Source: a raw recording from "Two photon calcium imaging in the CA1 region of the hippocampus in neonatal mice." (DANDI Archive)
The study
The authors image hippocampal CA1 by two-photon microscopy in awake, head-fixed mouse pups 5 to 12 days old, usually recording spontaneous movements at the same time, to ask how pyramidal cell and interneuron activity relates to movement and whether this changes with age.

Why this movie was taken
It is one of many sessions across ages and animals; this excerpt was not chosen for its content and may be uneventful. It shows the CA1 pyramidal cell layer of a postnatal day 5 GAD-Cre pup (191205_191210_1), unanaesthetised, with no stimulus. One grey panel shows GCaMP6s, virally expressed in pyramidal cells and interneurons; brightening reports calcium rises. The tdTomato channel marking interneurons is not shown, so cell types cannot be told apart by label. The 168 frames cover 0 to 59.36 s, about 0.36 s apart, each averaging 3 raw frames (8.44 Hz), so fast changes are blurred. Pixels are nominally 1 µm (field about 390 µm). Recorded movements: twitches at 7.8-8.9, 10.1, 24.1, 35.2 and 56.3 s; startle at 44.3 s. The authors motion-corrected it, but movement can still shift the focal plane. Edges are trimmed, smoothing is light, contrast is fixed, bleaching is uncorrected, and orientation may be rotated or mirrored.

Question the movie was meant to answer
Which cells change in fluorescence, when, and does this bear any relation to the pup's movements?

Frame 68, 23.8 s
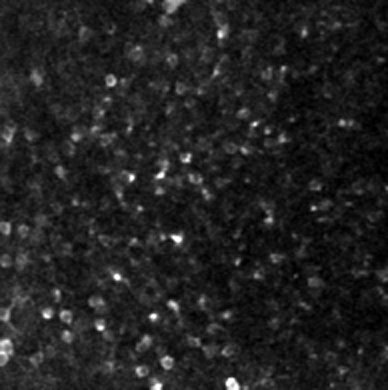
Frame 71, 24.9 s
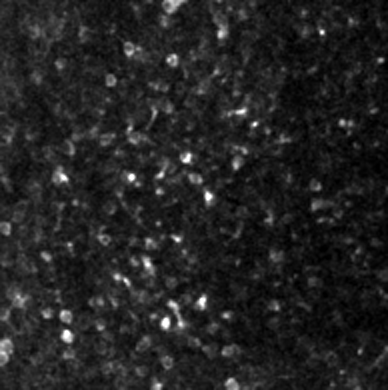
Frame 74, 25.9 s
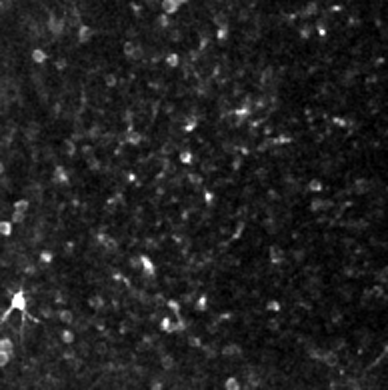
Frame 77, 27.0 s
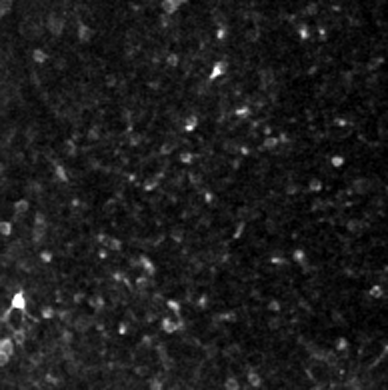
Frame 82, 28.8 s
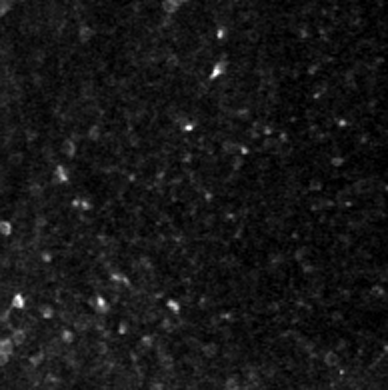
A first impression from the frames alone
Two adjoining compartments light in the same order in two waves: round body before the twitch, tapering segment after it. Frames: at 23.5-23.8 s the round body is bright and the segment is not. At 24.9 s, after the 24.1 s twitch, the segment is bright and the body has dimmed. At 55.8 s the body is again bright alone, and the segment joins by 56.9-57.6 s, after the 56.3 s twitch. At 3.2-3.6 s the segment instead flares with a soma-like body at its other end and the round body is not the brightest part, so these are probably two cells, or two compartments that can be active separately. Inference: one element may belong to the internally generated build-up and its neighbour to the movement-related swell, which would separate the two drives within about 20 µm. Alternatively, one dendrite may receive two inputs in sequence. Two repeats are few.

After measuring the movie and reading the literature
Two neighbouring neurons fire separately around pup twitches
Two touching bright spots in a newborn mouse's hippocampus that seemed to light in sequence around twitches are most likely parts of two separate neurons, and their similar order in two waves breaks when the traces are measured.

The decisive tests, tdTomato identity and the full unaveraged session, cannot be run here, so cell identity stays inferred.

In this five-day-old pup two bright elements touch in the lower left of the CA1 field. The first reader saw a round body light before a twitch and a tapering segment after it, in two waves. For the main peaks this holds in 2 of 2 waves: the segment peaks at 24.9 and 57.2 s, after the 24.1 and 56.3 s twitches, and the body is bright before them.

For onsets it holds in 1 of 2. In the second wave the segment and a dim soma at its far end first brighten at 54.4 s, nearly two seconds before the twitch and in the same frame as the body; light bleeding from the body cannot explain it. Segment and soma also fire at about 2.5, 29.9 and 50.1 s with no movement recorded and the body flat.

The simplest reading is two neurons. At the lowest threshold, 6 of 6 segment onsets come with a soma onset, and 1 of 3 body onsets with a segment onset. Regression gives two separate shapes, the segment running into its own soma. Against full independence, body and segment correlate at 0.34 even outside the waves, and small segment rises accompany 2 of 3 body onsets, though not beyond chance. Overlapping processes or weak coupling could do this.

Does the pair separate an internal drive from a movement drive? The segment rises clearly above still time in only 2 of 6 movement bouts, and the largest rise of all came in still time. Its average rise after movement beats every circular shift, but it was picked for that and 30 of 437 sites reach p<0.01. Across 437 active sites there is no significant tendency to keep one side of the twitch in both waves, in 12 of 12 settings, and a mixed pair within 20 µm appears in about a third of shuffles. The test would miss a weak preference, and one of two other P5 movies shows a weak excess.

In-plane motion is at most 0.1 px; axial shift was not measured directly. Projection onto one plane probably made two cells look like two compartments, and a short excerpt made two waves look like a rule.

Nearest known is the source paper: CA1 activity rises after movement at P5, with a median post-movement activity of 71%. Its group also describes the difficulty of overlapping, co-active cells in pup CA1. What is left as new is the description of one pair; its cause is untested.

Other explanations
1. One cell, or one dendrite receiving two inputs in sequence. For: they adjoin, both light in both waves, and share a residual r of 0.34. Against: the distal soma follows only the segment (6 of 6 events), each fires alone, maps separate. About 7%.

2. Two drives: body in the internal build-up, segment movement-tuned. For: post-minus-pre for the segment exceeds all 158 circular shifts and its soma gives p 0.03. Against: only 2 of 6 bouts are clearly above still time; 4 rises come without movement (2.5, 29.9, 50.1, 54.4 s); it was chosen after being seen, and 30 of 437 sites reach p<0.01. Loose movement association of this one cell about 25%; two drives shown by this pair about 5%.

3. Axial displacement changing which element is in focus. For: frame 161 looks smeared at one neighbour, whose intensity dips about 10%. Against: large segment and soma rises also with no movement recorded. Only in-plane whole-frame shift was measured, so small axial contributions at 24.5 and 56.9 s are untested. About 3% as the main cause.

4. Bleed of body light into the segment. Against: at most 0.11.

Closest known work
Nearest: PMC9363116 (opened in part). Same dataset; same rise in CA1 activity after movement at P5 and movement-associated cells; differs in being population-level, with no neighbour order. Left as new: only the description of this one pair.

PMC7438055 (DeepCINAC, opened in part): says densely packed, overlapping, co-active cells in pup CA1 make transients hard to attribute, which is the ambiguity here; it is a method.

PMC10217913 (opened in part): somatosensory input evokes early sharp waves in neonatal rats, and such waves also arise without movement; electrodes, no cell pairs.

PMC11082381 (opened in part): entorhinal firing precedes CA1 in early sharp waves; other level and a scale of about 20 ms.

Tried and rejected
- Fixed order over the clip: breaks at 54.38 s.
- One cell against two: joint regression and onset matching favour two; residual body-segment correlation 0.34 goes the other way.
- Wave-to-wave consistency: none at the first setting or in 12 of 12 settings (at the loosest threshold, k=4, the odds ratio leans towards switching sides, 0.29-0.31, not significant).
- Agreement across movements: main 0.375, below its null of 0.442 (95% 0.391-0.494); main, two twitches only, 0.467 against 0.494; rec_15974723 0.423 against 0.478; rec_15974721 0.606 against 0.530 (p 0.015). Injecting 50 consistent sites in the main movie was detected (0.523, p 0.01).
- Segment against still time: 2 of 6 bouts, weaker than the circular-shift result.
- Bleed-through and in-plane motion: rejected.
- DATA PROCESSING: 3-frame averaging can hide order within 0.36 s and makes the 54.38 s onsets look simultaneous, but not create lags of 1-2 s; single-plane projection makes separate cells look joined and probably made the 'two compartments'; a 59 s excerpt with two big waves makes a repeated order look regular.
- A check failed (argument error) and was rerun as a check.

